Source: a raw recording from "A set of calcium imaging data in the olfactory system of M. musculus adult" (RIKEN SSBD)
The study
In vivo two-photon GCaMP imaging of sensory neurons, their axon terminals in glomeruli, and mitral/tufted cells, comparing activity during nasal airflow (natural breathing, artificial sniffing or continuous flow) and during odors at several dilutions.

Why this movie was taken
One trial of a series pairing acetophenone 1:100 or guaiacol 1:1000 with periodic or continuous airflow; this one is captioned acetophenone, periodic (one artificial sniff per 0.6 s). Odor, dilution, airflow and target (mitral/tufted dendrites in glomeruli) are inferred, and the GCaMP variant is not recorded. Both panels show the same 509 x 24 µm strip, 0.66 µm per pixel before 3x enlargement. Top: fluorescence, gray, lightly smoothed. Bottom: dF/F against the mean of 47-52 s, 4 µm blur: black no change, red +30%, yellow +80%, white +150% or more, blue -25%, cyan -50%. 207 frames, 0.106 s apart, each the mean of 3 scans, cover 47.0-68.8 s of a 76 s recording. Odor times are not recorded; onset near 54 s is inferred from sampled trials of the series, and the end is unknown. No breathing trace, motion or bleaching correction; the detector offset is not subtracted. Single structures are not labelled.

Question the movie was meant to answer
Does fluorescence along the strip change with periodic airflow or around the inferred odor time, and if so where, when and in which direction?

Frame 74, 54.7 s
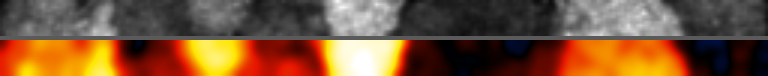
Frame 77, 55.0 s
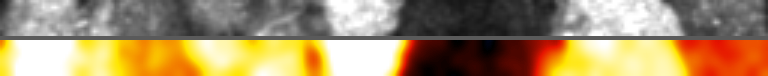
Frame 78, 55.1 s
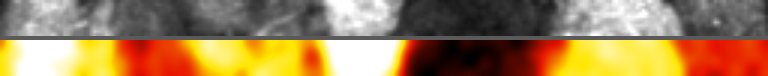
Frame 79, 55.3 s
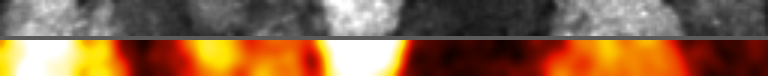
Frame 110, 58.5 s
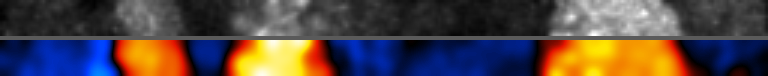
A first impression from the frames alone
The most strongly excited glomeruli fire one long burst, then fall silent below baseline while odor bursts continue next door. Seen: both exceed 150% at 55.0 s, decline over about 2 s without clear sniff modulation, cross below their mean near 57.1 s, and stay about 20-30% below to 68.8 s with little airflow rhythm. Neighbours burst with each sniff until about 60.4 s. The silence starts during the inferred odor and outlasts it by about 8 s, so odor withdrawal does not release it. Inference: depolarization block of overdriven sensory neurons, presynaptic inhibition, or block or after-hyperpolarization of the mitral/tufted cells. Loss of airflow peaks alone cannot explain levels below the pre-odor troughs, so tonic between-sniff calcium is lost too. Earlier notes report that guaiacol leaves the same two pulsing until odor end, which suggests dependence on odor or drive strength.

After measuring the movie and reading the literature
Some smell units burst once, then stay silent
In one imaged strip of a mouse's olfactory bulb, acetophenone made four smell-processing regions give a single calcium burst of about 1-2 s and then stay below their resting level to the end of the movie in all three trials, while three neighbouring regions kept answering every sniff; guaiacol drove three of the same four regions without shutting them down until it stopped.

What cannot be tested comes first: these movies hold no sensory-axon signal, blank odor, dilution series or drug, and the probable source paper could not be read. Cause and site of the silence are inference.

Mitral and tufted cells are excited in glomeruli, each fed by sensory neurons carrying one receptor type (established). Before odor several regions of this strip follow each artificial sniff. When acetophenone arrives, three regions (B, D, E) burst with every sniff for about 6 s. Four others, the far-end domain and patch of the note plus a narrow strip and a domain it missed, burst once, decay over 1-2 s and go below baseline while the neighbours still pulse. This holds in 12 of 12 region-trials over three acetophenone trials. In three guaiacol trials far-end, patch and third domain pulse until odor end in 9 of 9; the narrow strip responds weakly. After acetophenone far-end and patch stay below even their pre-odor troughs, and their air rhythm falls from 13-16% to 0.6-1.7%. Under continuous airflow, with no rhythm to lose, they still fall, so tonic calcium is lost. Lateral shift is at most 0.6 px; axial motion is untested but would not follow odor identity.

Several measurements go against the first reading. Strength of excitation, as calcium shows it, does not mark the silenced regions: absolute peaks are about equal for the two odors, and the larger dF/F of far-end and patch comes from a lower pre-odor level. Saturation could hide a difference. Onset gives no clean affinity ranking: silenced regions lead by 48-56 ms on average, under one frame, but pulsing E precedes silenced far-end in 3 of 3 trials. Silence during odor is incomplete in two regions. Silence after odor is shared by pulsing B and D, and by far-end and patch after guaiacol. What remains special is the early collapse, and the absent recovery of far-end and patch: 0-2 points after acetophenone against 11-33 after guaiacol.

I favour collapse of excitatory input by peripheral adaptation or depolarization silencing (about 55%), over inhibition (about 22%) and block of the imaged dendrites (about 17%). The nearest opened paper, PMC8059884, reports glutamate input switching from inhalation-locked to highly adapting at higher concentration. What is left beyond it is the long loss of sniff and tonic calcium and the two-odor contrast within regions. Figure 8 or S8 of the probable source likely plots these trials. This is a well-replicated instance of strong-odor adaptation in one strip, presumably one mouse.

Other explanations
1. Presynaptic GABA-B/D2, intraglomerular or lateral inhibition: about 22%. For: drive-linked suppression and non-monotonic mitral/tufted glomeruli are reported (PMC11908152); the dark region falls mildly with acetophenone (-26%). Against: equally high first peaks with guaiacol leave pulsing intact. Untested.
2. Block or after-hyperpolarization of the mitral/tufted dendrites: about 17%. For: they are the imaged cells and a plateau precedes silence. Against: equal absolute peaks without collapse in guaiacol, weakened by saturation. Untested.
3. Receptor-level inhibition emerging after the burst: about 3%.
4. Drift, defocus, bleaching: under 3%. Lateral shift 0.6 px or less; odor-specific in 3 versus 3 trials. Axial motion has no direct test.
5. Loss of airflow or odor: under 1%; neighbours pulse throughout.
6. Carry-over from earlier trials: cannot be excluded as a contributor, since F0 of A and P is lower in acetophenone trials; it would enlarge dF/F peaks but not cause the drop below each trial's own baseline.

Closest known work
NEAREST OPENED: PMC8059884 (Moran, Eiting, Wachowiak 2021; passages read). Same: mitral/tufted dendrites in glomeruli, artificial inhalation; many glomerulus-odor pairs change from inhalation-locked to highly adapting glutamate at higher concentration, others little or not; suppression below baseline occurs. Differs: glutamate, 2-4 s odors, analysis to 0.5 s after odor. Left as new: the loss of sniff and tonic calcium lasting at least 8 s beyond odor, and the within-region contrast of two odors with equal calcium peaks.
Lecoq, Tiret, Charpak 2009 (PMC6666444; not openable; known via): fast peripheral adaptation at high odor concentration in anesthetized rats; closest in concept, traces unchecked.
PMC4585128 (opened): 30 s odor depresses mitral/tufted-side glomerular responses for minutes, nerve stimulation spared; moderate concentration, later test pulses.
PMC7198493 (opened): depolarization-induced silencing of sensory neurons, strong without OMP; a mechanism, not glomerular calcium.
PMC11908152 (opened): non-monotonic mitral/tufted glomeruli, stated not to be rapid adaptation.
PMC8474650 (opened): bulb contributes to adaptation across repeated odors.
PMC7335155, PMC6597857 (opened): context on antagonism and inhalation-linked suppression.

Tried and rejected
Lateral drift (0.6 px or less). Airflow loss (E rhythmic after odor). Calcium peak as predictor, relative and absolute (fails). Onset lead as evidence of affinity (mean lead 48-56 ms, but E precedes A in 3 of 3). 'Only air peaks are lost' (baseline falls under continuous airflow). Spillover as source of residual rhythm in P (partly supported).
Projection, averaging, excerpting: single plane, no projection. Three-scan averaging (0.106 s) resolves the 0.6 s sniff in neighbours, so it cannot erase rhythm in A and P; it limits onset timing. The 4 µm blur affects only the colour panel; the gray panel agrees. The excerpt ends at 68.8 s of 76 s, so 'stays silent' means to that time.
A first script failed; the output of a check was cut and completed by; that of a check was cut within trial 22, whose values come from a check and its first line. Checks reached no paper; a check found no closer match.

